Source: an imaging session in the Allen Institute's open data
# Visual cortex dips and rebounds at rest and follows the picture on the run

The mouse in this session was supposed to lick whenever a flashing picture changed. It earned eight rewards in about ten minutes and never earned another. Soon afterwards it began to run, and it ran for most of the remaining three quarters of an hour. The same 1,534 neurons in primary visual cortex (V1) therefore saw thousands of flashes of the same eight pictures, in two very different states and almost free of rewards.

While the mouse ran, the circuit followed each flash faithfully, switching on with the picture and off after it. While the mouse sat, the circuit answered weakly, fell quiet, and then rebounded in front of a blank screen. Mere fidgeting removed most of this swing and began to strengthen the picture signal, which kept growing as the mouse broke into a run.

## The circuit and the experiment

V1 receives signals from the eye through the thalamus. In its layer 2/3, excitatory neurons, outnumbering their inhibitory neighbours several times over, combine these signals and pass them to other cortical areas. Above them lies layer 1, whose few neurons are inhibitory and sit among axons from distant parts of the brain.

This five-month-old male mouse, studied at the Allen Institute, made the fast calcium indicator jGCaMP8s in neurons of all types, concentrated in their cell bodies. Excitatory and inhibitory cells were thus recorded together but cannot be told apart. A two-photon microscope sampled eight planes, each 400 µm across and 42 to 312 µm deep, 9.5 times a second. Flashes fell at varying moments between samples, so averages reveal finer timing. Activity is given as the percentage change in fluorescence (ΔF/F), an indirect measure of firing.

For an hour, a natural picture appeared for 250 ms every 750 ms. It repeated several times and then changed to another. About 4% of flashes were omitted. Five minutes of blank grey screen came before and after. In the standard schedule, this stage uses a second set of pictures that the mouse has met only recently.

The mouse reported 8 of 339 test changes. Hardly any licks followed these rewards or five free ones at the start, so either water was not reaching it or the sensor missed licks. From the fifteenth minute on, it was running during 81% of flashes, typically at 40 cm/s. Below, "running" means faster than 10 cm/s (2,963 flashes) and "still" means slower than 1 cm/s (960 flashes). All measurements come from this one session. Other work is named as such.

## The resting circuit dips and rebounds after each picture

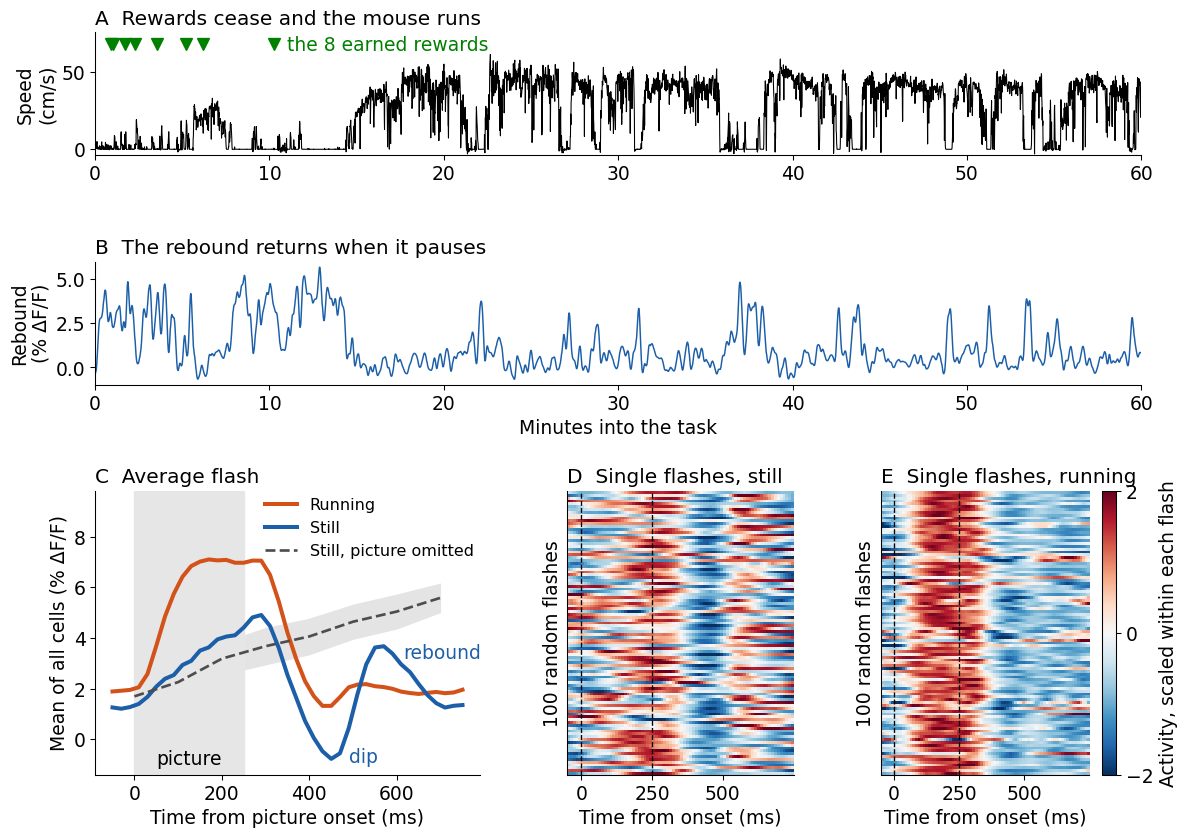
During running, population activity rose to a plateau within about 150 ms and dropped back once the picture ended (panel C). At rest it climbed slowly to 4.9% ΔF/F, then plunged to −0.7%, below its level before the flash. This dip came 200 ms after the picture had gone. About 120 ms later, activity rebounded to 3.7% before sagging again.

The rise from dip to rebound, averaged over about 100 ms at each end, was 3.6% at rest and 0.4% during running. It shows on single flashes (panels D and E): 69% of still flashes had a rebound larger than 95% of running flashes did. It was reliable in 61% of cells, ranging from 24% of cells at 82 µm to 90% at 312 µm.

The rebound did not replay the picture. All eight pictures produced it at similar strength, between 2.9% and 4.3%. Selective cells rebounded less after their favourite picture, whose response was still fading, than after their least favourite (2.4% against 5.1%).

Nor was the rebound extra activity. On 32 omissions at rest, the swing vanished and the circuit simply climbed, reaching 5.0% when the rebound would have come (dashed line in panel C). Much of the slow rise during a picture thus happened without one. A picture's main effect on the resting average was to suppress it afterwards, and the rebound was a brief, partial escape.

The mouse sat mostly at the start of the hour, so slow drift could have posed as an effect of state. However, the rebound came back in later pauses (panel B), at 3.1% against 3.9% early on, and it was only 0.4% during early running. The surrounding mesh of axons and dendrites, the neuropil, also rebounded strongly, and its light leaks into cells. With that signal subtracted in full, 31% of cells still rebounded reliably, and the growth in size with depth largely disappeared. The event is clearly widespread, but the exact share of cells that fire in it is uncertain.

The dip and the following sag lay about 280 ms apart, equal to one cycle at 3.6 Hz. Other work has found that visual stimuli evoke 3–5 Hz oscillations in mouse V1 (Einstein and colleagues, 2017). This rhythm has been tied to the loop between thalamus and cortex (Nestvogel and McCormick, 2022), and running damps similar oscillations (Horrocks and colleagues, 2024). The rebound may be one beat of that rhythm. Thalamic cells that have been briefly inhibited tend to fire a burst on release, which would deliver an unselective volley. The thalamus was not recorded, and waning inhibition within the cortex could also contribute.

Two observations limit the comparison. When an omission left room for further beats, the average showed no clear train of them. And although the published oscillation reduces responsiveness, a large rebound here hardly predicted a weaker picture signal on the next flash (correlation −0.07, not significant).

## Fidgeting weakens the rebound, and the picture signal grows with speed

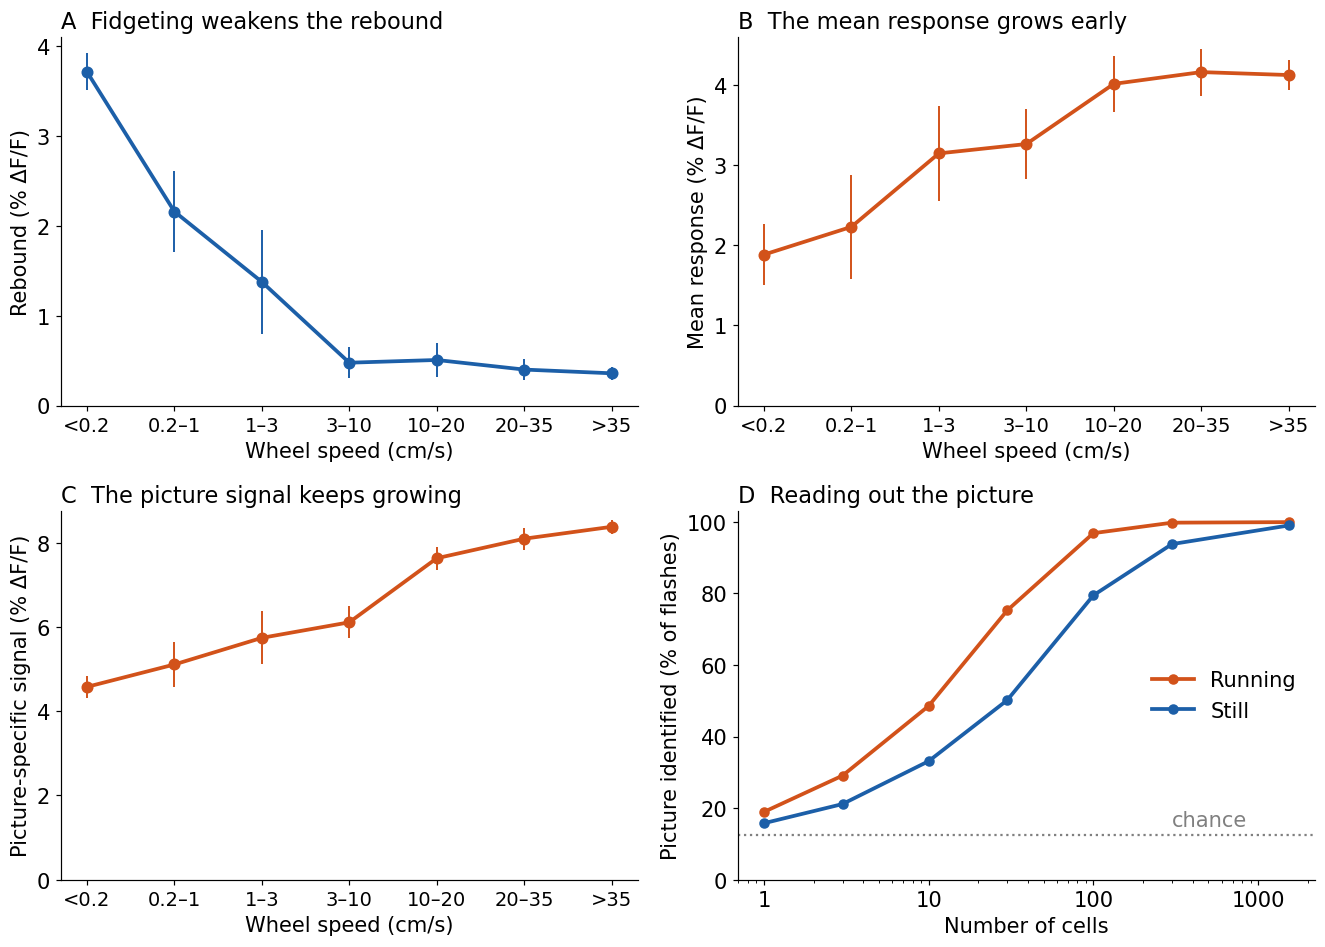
The rebound was sensitive to very little movement (panel A). It measured 3.7% with the wheel motionless, 2.2% when the wheel stirred at under 1 cm/s, and 1.4% at 1–3 cm/s. By 3–10 cm/s it was down to 0.5%. The two fidgeting ranges hold only about 100 flashes each, and bars show 95% intervals.

Responses to the picture also began to grow well short of running. The mean response to a repeated picture rose from 1.9% with the wheel motionless to 3.2% at 1–3 cm/s, over half of the way to its running level of 4.1% (panel B). The picture-specific signal, meaning how widely a cell's activity varies among the eight pictures once noise is discounted, grew more gradually (panel C). It was 4.6% with the wheel motionless, 5.7% at 1–3 cm/s, 7.6% at 10–20 cm/s and 8.4% at the fastest speeds. More than half of this gain came after the rebound had all but gone.

The boost was large. The average cell's response to its preferred picture, with preference judged on separate trials in each state, was 12.7% during running and 5.9% at rest. Even pictures chosen as best at rest drew more activity during running, 8.3%. Nor was the rebound simply what follows a weak response, because running flashes with equally weak responses still largely lacked it.

Other work shows that running raises visual responses and activates VIP interneurons (Fu and colleagues, 2014). These inhibitory cells inhibit other inhibitory cells and so release excitatory neurons. One guess is that mild arousal suffices to stop the thalamus from bursting, while amplification keeps building with locomotion. A single graded arousal signal acting on two targets of different sensitivity would be enough.

## A hundred cells suffice on the run

During running, 87% of cells responded differently to different pictures, against 0.1% when picture labels were shuffled. The share was still 79% after full subtraction of the neuropil. It rose with depth, from about 60% in the top two planes to 94% or more from 200 µm down.

A simple weighted readout, tested on stretches of the session it had not seen, could name the picture from one flash (panel D above). Thirty random cells were right 75% of the time during running and 50% at rest, where chance is 12.5%. A hundred cells reached 97% and 79%. The resting circuit needed roughly three times as many cells for the same accuracy. Its cells responded less and also fluctuated together more, with a mean correlation between pairs of 0.06 against 0.03. Even so, the whole resting population identified 98% of flashes. The same cells also betrayed the state itself: a hundred of them told running from stillness with 91% accuracy.

Unexpectedly, running did more than scale the responses. Allowing for noise, the pattern of picture preferences across cells correlated at only about 0.6 between states, against 0.9 between early and late running. Enough was shared that a readout built during running still named 92% of pictures at rest. The circuit may weight its inputs differently in the two states. A duller explanation is equally open: a shift of gaze during running would place different parts of each picture over each cell's receptive field, and eye position was not available.

## Cells respond in a repeatable order that does not follow depth

Among 682 strongly responding cells, nearly all deeper than 100 µm, the median cell reached half of its peak 100 ms after picture onset during running. The fastest tenth did so within 60 ms, and the slowest tenth took 170 ms or more. This order was very stable, correlating at 0.91 between independent halves of the trials. It depended partly on the picture, however, correlating at only 0.58 between each cell's two best pictures. At rest, the pooled response of these cells reached half height 25 ms later than during running.

The textbook flow from deep input layers upward did not appear as an orderly wave. Timing was unrelated to depth overall (correlation −0.03). Cells at 236 µm were earliest, at 75 ms, while those at 312 µm took 115 ms, about the same as those at 123 µm. Each depth probably mixes cells driven directly by incoming signals with cells that wait for their neighbours. Differences in calcium handling could also contribute to a cell's place in the order.

## The cortex marks changes that the mouse no longer reports

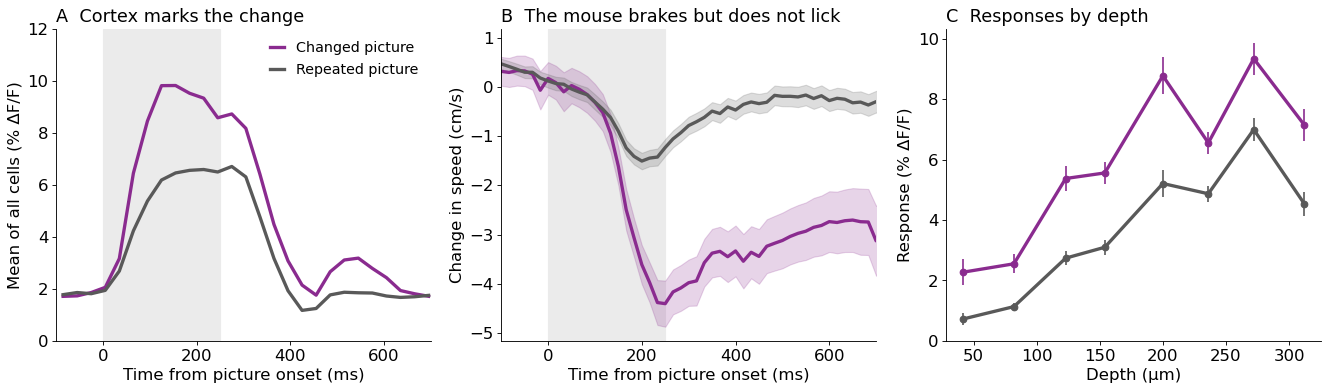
During running, a changed picture evoked a mean response of 6.4%, against 3.9% for a repeated one. The difference emerged about 50 to 70 ms after onset (panel A). It was reliable in 37% of cells, and about 1% showed the opposite. The extra response lasted essentially one flash: the second showing was already down to 3.9%. A hundred cells told a change from the preceding repeat on 78% of trials, and all cells did so on 95%.

Superficial cells responded least but, in proportion, favoured changes most (panel C). Change responses were 2.4 times repeat responses above 100 µm, 1.8 times at 123–200 µm, and 1.4 times deeper down, although the absolute gap was smallest near the surface. At rest, changes evoked 4.4% and repeats 1.9%. The extra response to a change was thus about 2.5 percentage points in both states, although the response to repeats differed twofold. The simplest mechanism is adaptation, in which synapses used by the repeated picture weaken and a new picture arrives through fresh ones. The constant increment hints that running does not just multiply whatever comes in, and may also help the circuit keep answering repeats.

The changes did reach behaviour. After its last reward, the mouse registered no correctly timed lick to any of 284 changes. Yet on 199 changes met at speed, it slowed by 3.5 cm/s on average from about 41 cm/s, against 0.6 cm/s after repeats (panel B). Extra braking began about 150 ms after onset, some 100 ms after the cortex had marked the change, so braking cannot have caused the early cortical signal. The mouse's failure to collect rewards was not a failure to see.

Whether these cells drive the braking is unproven. Pictures that excited them more brought harder braking (correlation 0.84 across the eight), but for a given picture, larger responses did not (−0.04). Braking also halved over the session, from 5.1 to 2.4 cm/s, while the cortical increment fell by only about a sixth. Braking could be a remnant of the trained stop-and-lick response, or an orienting reflex that bypasses these cells.

## Cells that seem to notice omissions prefer a blank screen

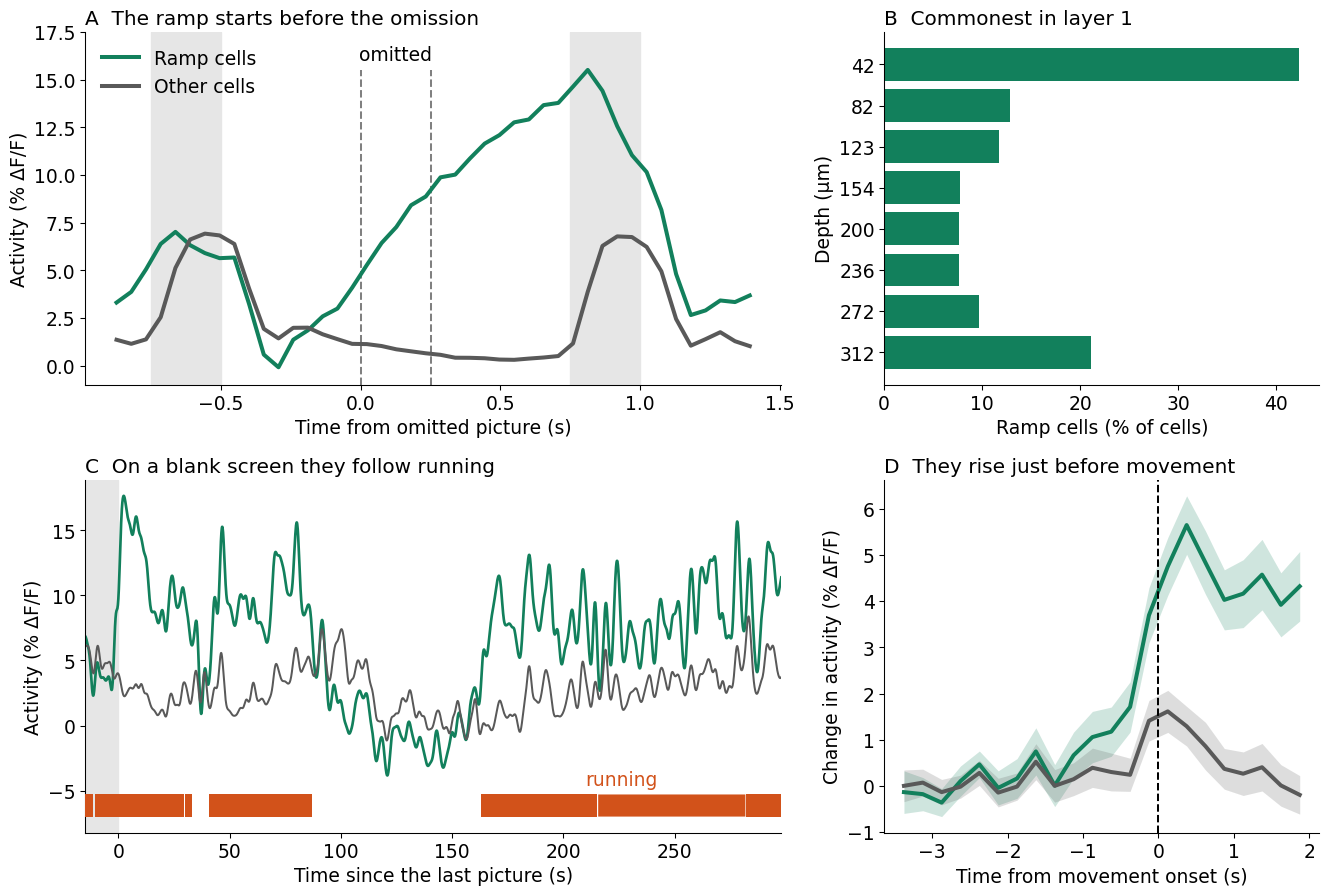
When a picture was omitted during running, 176 cells (11%) climbed steadily until the next one arrived (panel A). About one would be expected by chance, and a similar number, 180, declined. Ramp cells picked on half of the omissions rose by 12% ΔF/F on the other half. The neuropil around them rose only a tenth as much as they did, and they ramped whether or not the mouse slowed.

They made up 42% of the 52 cells in layer 1, 9% of cells between 123 and 272 µm, and 21% at 312 µm (panel B).

These cells might seem to signal a violated expectation, but their timing argues otherwise. Their activity bottomed out about 200 ms after each picture ended and began climbing at once. The slope was 15% per second before the missing picture was due and 17% per second after, with no reliable difference. When the pictures stopped for good, the cells stayed active for minutes, provided the mouse ran (panel C). They averaged 9.0% while it ran facing the blank screen, 4.9% while it ran among pictures, and 0.4% when it sat facing the blank screen. Before the day's first picture, they already averaged 8.4% during movement, against 3.5% at rest.

Most likely, movement raises these cells' steady activity, each picture knocks them down, and an omission gives them longer to recover. Recovery is not the whole story, though. By the end of an omission they reached 14% during running and 10% even at rest, overshooting their long-run level on a blank screen in both states.

In other work, VIP interneurons ramp through omissions of familiar pictures (Garrett and colleagues, 2020) and are suppressed by high contrast (Millman and colleagues, 2020). Electrical recordings in this task likewise show ramps passing unbroken through the omission (Nitzan and Buzsáki, 2025). The layer 1 ramp cells here are almost certainly inhibitory, given where they lie. That the deeper ones include VIP cells is a guess.

## Ramp cells stir just before the wheel does

The mouse started moving 55 times after at least four seconds of stillness. Ramp cells rose clearly in the last third of a second before these starts, and other cells rose less (panel D above). An earlier warning was faint. Between 1.1 and 0.35 s before a start, ramp cells were up by 1.1% ΔF/F, against 0.3% for other cells, and exceeded a random still moment only 62% of the time. With starts timed from the wheel's first tremor, this early rise shrank to 0.7% and was only marginally reliable.

The rebound gave no reliable warning, but it was nearly gone on the first flash after a start. It returned within about a second and a half of stopping. Both changes fit an arousal signal that reaches cortex as movement begins, although small face or posture movements could have preceded the wheel's. The eight rewarded licks were too few to show what precedes a decision to lick.

## What this session adds

In this mouse, the upper layers of V1 carried the picture's identity in both states and flagged its changes long after rewards had ceased. What state altered was the size, shape and pattern of the response. In the resting circuit, each picture set off a shared, unselective dip and rebound. Slight movement quieted that swing, while the picture signal grew over a wider range of speeds and nearly doubled. Whether one pathway or two produce these changes is the main open question, and answering it would take recordings of the thalamus and the pupil alongside cortical cells of known type.

